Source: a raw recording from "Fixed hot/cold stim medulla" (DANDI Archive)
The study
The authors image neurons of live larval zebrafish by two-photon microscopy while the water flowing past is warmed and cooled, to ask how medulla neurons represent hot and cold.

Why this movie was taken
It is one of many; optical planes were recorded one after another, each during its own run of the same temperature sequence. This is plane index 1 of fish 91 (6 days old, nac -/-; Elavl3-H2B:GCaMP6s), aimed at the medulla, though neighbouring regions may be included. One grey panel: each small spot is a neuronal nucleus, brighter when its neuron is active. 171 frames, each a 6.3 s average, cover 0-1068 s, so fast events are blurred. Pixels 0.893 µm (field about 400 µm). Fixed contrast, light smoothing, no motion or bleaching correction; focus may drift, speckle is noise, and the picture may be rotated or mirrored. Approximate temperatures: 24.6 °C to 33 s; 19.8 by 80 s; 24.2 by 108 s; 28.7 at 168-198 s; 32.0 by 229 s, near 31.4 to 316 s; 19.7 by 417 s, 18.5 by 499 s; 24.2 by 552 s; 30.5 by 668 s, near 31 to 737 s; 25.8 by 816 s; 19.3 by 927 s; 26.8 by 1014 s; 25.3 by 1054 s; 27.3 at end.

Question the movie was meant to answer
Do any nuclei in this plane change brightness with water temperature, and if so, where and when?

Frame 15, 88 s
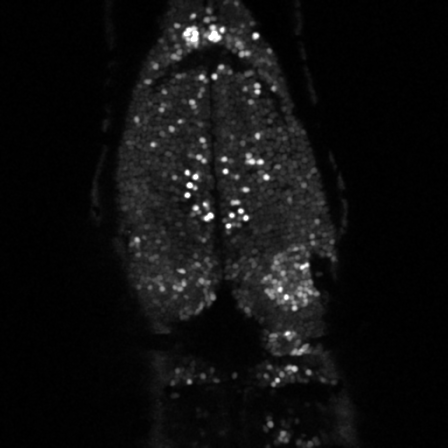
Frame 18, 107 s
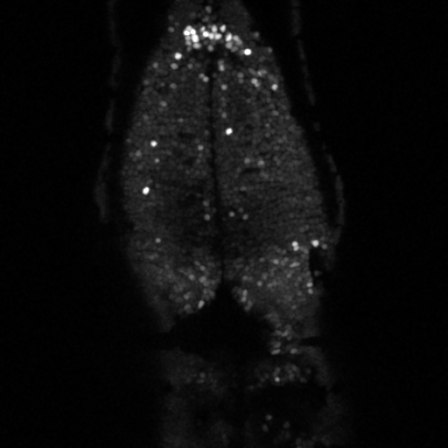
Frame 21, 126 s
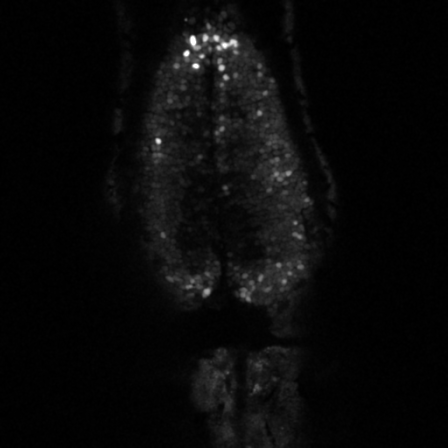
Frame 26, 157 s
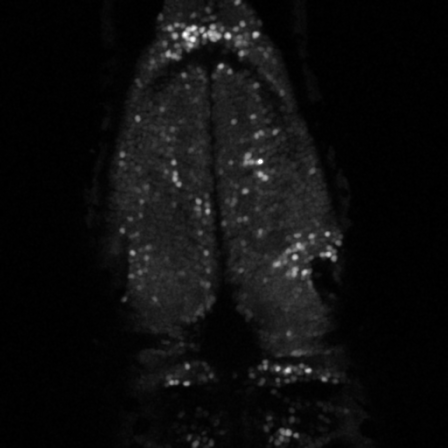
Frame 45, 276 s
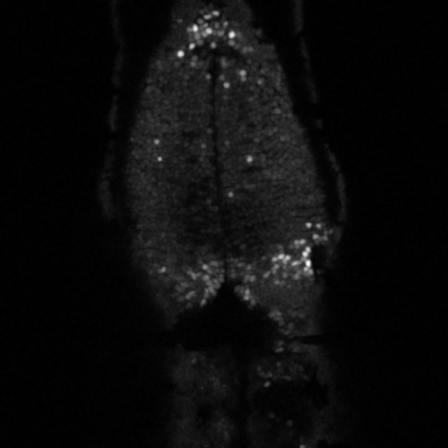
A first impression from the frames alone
Cold-on neurons seem to start switching off while the water is still colder than their switch-on temperature. Seen: these nuclei pass half of their cold level near 21-22 °C in both directions. They already dim at 88-94 s, just after the 19.8 °C minimum, and have lost about a third of their signal by 986 s, when the water is only about 20.4 °C. From 515 to 528 s they nearly vanish. Known: the nuclear sensor decays slowly and brain temperature lags the water, so a pure cold thermometer should appear to switch off at a warmer temperature than it switched on. Inference: equal apparent thresholds could hide firing that stops early, as if rising temperature actively suppresses the cells. They would then combine cold level with a warming brake, which the notes' simple cold-threshold reading does not explain.

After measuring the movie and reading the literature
Warming brake on cold neurons not shown
In one fish larva, a small group of midline brain neurons that light up in cold water gave no reliable sign of being actively shut off by warming: they switched off at a warmer, not colder, temperature when the water warmed faster, although a weak brake hidden by sensor and tissue delays cannot be ruled out.

Do the cold-on nuclei beside the midline stop firing early because warming suppresses them? What cannot be tested comes first: sensor decay was not measured independently, temperature in the brain is unknown, and a useful small warming step below 20 °C is missing. Only 14 persistent midline nuclei, in one plane of one fish, were counted.

The nuclei are clear and respond in all three cold episodes. In episode 2 their median passes half level near 21 °C both on cooling and on warming and is gone by 531-537 s, at steady depth. That part of the observation is right. In episode 3 the persistent cells are intact at 984 s and 87% at 990 s; the early loss reported comes from a looser set that includes adapting cells. Dimming at 88-94 s is real but coincides with a depth shift and water already above 21 °C.

Whether equal thresholds hide an early stop depends on sensor decay. Fastest decays suggest at most about 4-6 s. At 4 s, switch-off minus switch-on is -0.05 °C in episode 2 (6 of 12 cells negative) and +0.45 °C in episode 3 (5 of 13). At 6 s, episode 2 leans early, -0.31 °C (8 of 13, p 0.24), so a small early stop is not excluded. An 8 s decay makes it larger but gives negative firing.

The ramps differ in speed. When warming was twice as fast, switch-off came at a warmer temperature in 14 of 14 cells raw and 12 of 14 after 4 s deconvolution. A dominant warming brake predicts the reverse; lag predicts this. Time spent in the cold also differed, so a history effect is possible. In held-out prediction a warming term did not improve on plain temperature (R2 0.781 vs 0.798), while a cooling-rate term helped slightly (0.830).

In other planes most cold-on cells fade during the cold hold, before warming (median late/early 0.20-0.46), as adaptation or phasic cooling responses would. Among non-fading cells, early switch-off was significant in one of three testable movies and one episode there (12 of 14 cells); it did not recur in that plane's next episode.

Could processing have made the pattern? Averaging 6.3 s per frame and the clipped display blunt and shift half-crossings by up to several tenths of a degree; piecewise, approximate temperatures add as much. These could create or hide the small differences discussed, but not the cold responses themselves.

Warming silences cold-driven firing, with hysteresis, in mammalian endings and fibres. No source paper was found. The observation is partly right, the brake is not supported, and interest is low.

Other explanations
- Warming brake: not needed, wrong direction across ramp speeds, but a brake weaker than the total lag would be masked, since lag and brake nearly cancel on ramps. About 10%.
- History-dependent threshold or slow adaptation in the midline cells: switch-off is warmest after the shortest cold (near 22 °C, episode 1) and coolest after the longest (21.1 °C, episode 2). Ramp speed and time in cold are confounded over three episodes, so the 14-of-14 result could reflect this instead. About 10%.
- Cooling-rate boost: best held-out prediction in the midline set (R2 0.830 vs tonic 0.798), plane 8 (0.486 vs 0.387) and fish 88 (0.642 vs 0.603), not in plane 9 (0.241 vs 0.246). A phasic cooling part is thus better supported than a warming brake; it can coexist with the main reading.
- Logged-temperature lag: a few seconds equals 0.3-0.7 °C, larger than the episode 2 median; could fake or hide a lead.
- Depth shift: unlikely at 500-531 s, possible at 82-110 s and moderate at 965-1002 s (PC1 +9 to -13).

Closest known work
- PMC4591370 (opened, passages): model and recordings of mouse corneal cold endings that fire on cooling, fall silent on rewarming and show hysteresis by TRPM8 desensitisation. Same: the proposed early stop. Differs: peripheral, mammalian, and our midline cells show no reliable early stop.
- PMC7272120 (opened, passages): mouse C-fibres with cool-driven firing silenced by warming. Same: warming ends cold activity. Differs: primary afferents.
- PMC4843090 (abstract only): insect cold receptors excited by cooling, inhibited by warming.
Left as new: only that persistent and adapting cold-on cells coexist in this fish's hindbrain, an unsurprising case; no novelty is claimed for the brake.

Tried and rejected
- Deconvolution at 0-8 s: the sign of the midline hysteresis shifts from slightly positive to slightly negative as the assumed decay grows; no median midline early stop is significant in a check.
- First-crossing rule gave -0.48 °C in episode 3 (5 of 10 negative); the last-crossing rule gave +0.52 °C for the same 11-cell set. Both reported.
- Joint fits: warming term equals time shift in midline cells (R2 0.814 each); both beat no-shift tonic (0.758), an in-sample gain absent in held-out prediction.
- Other cells as log-lag control: early-off front, rear and lateral cells are confounded by adaptation.
- Adaptation versus hysteresis across cells: no correlation in the main plane (rho -0.02), against adaptation explaining cell-to-cell spread there.
- One failed script.

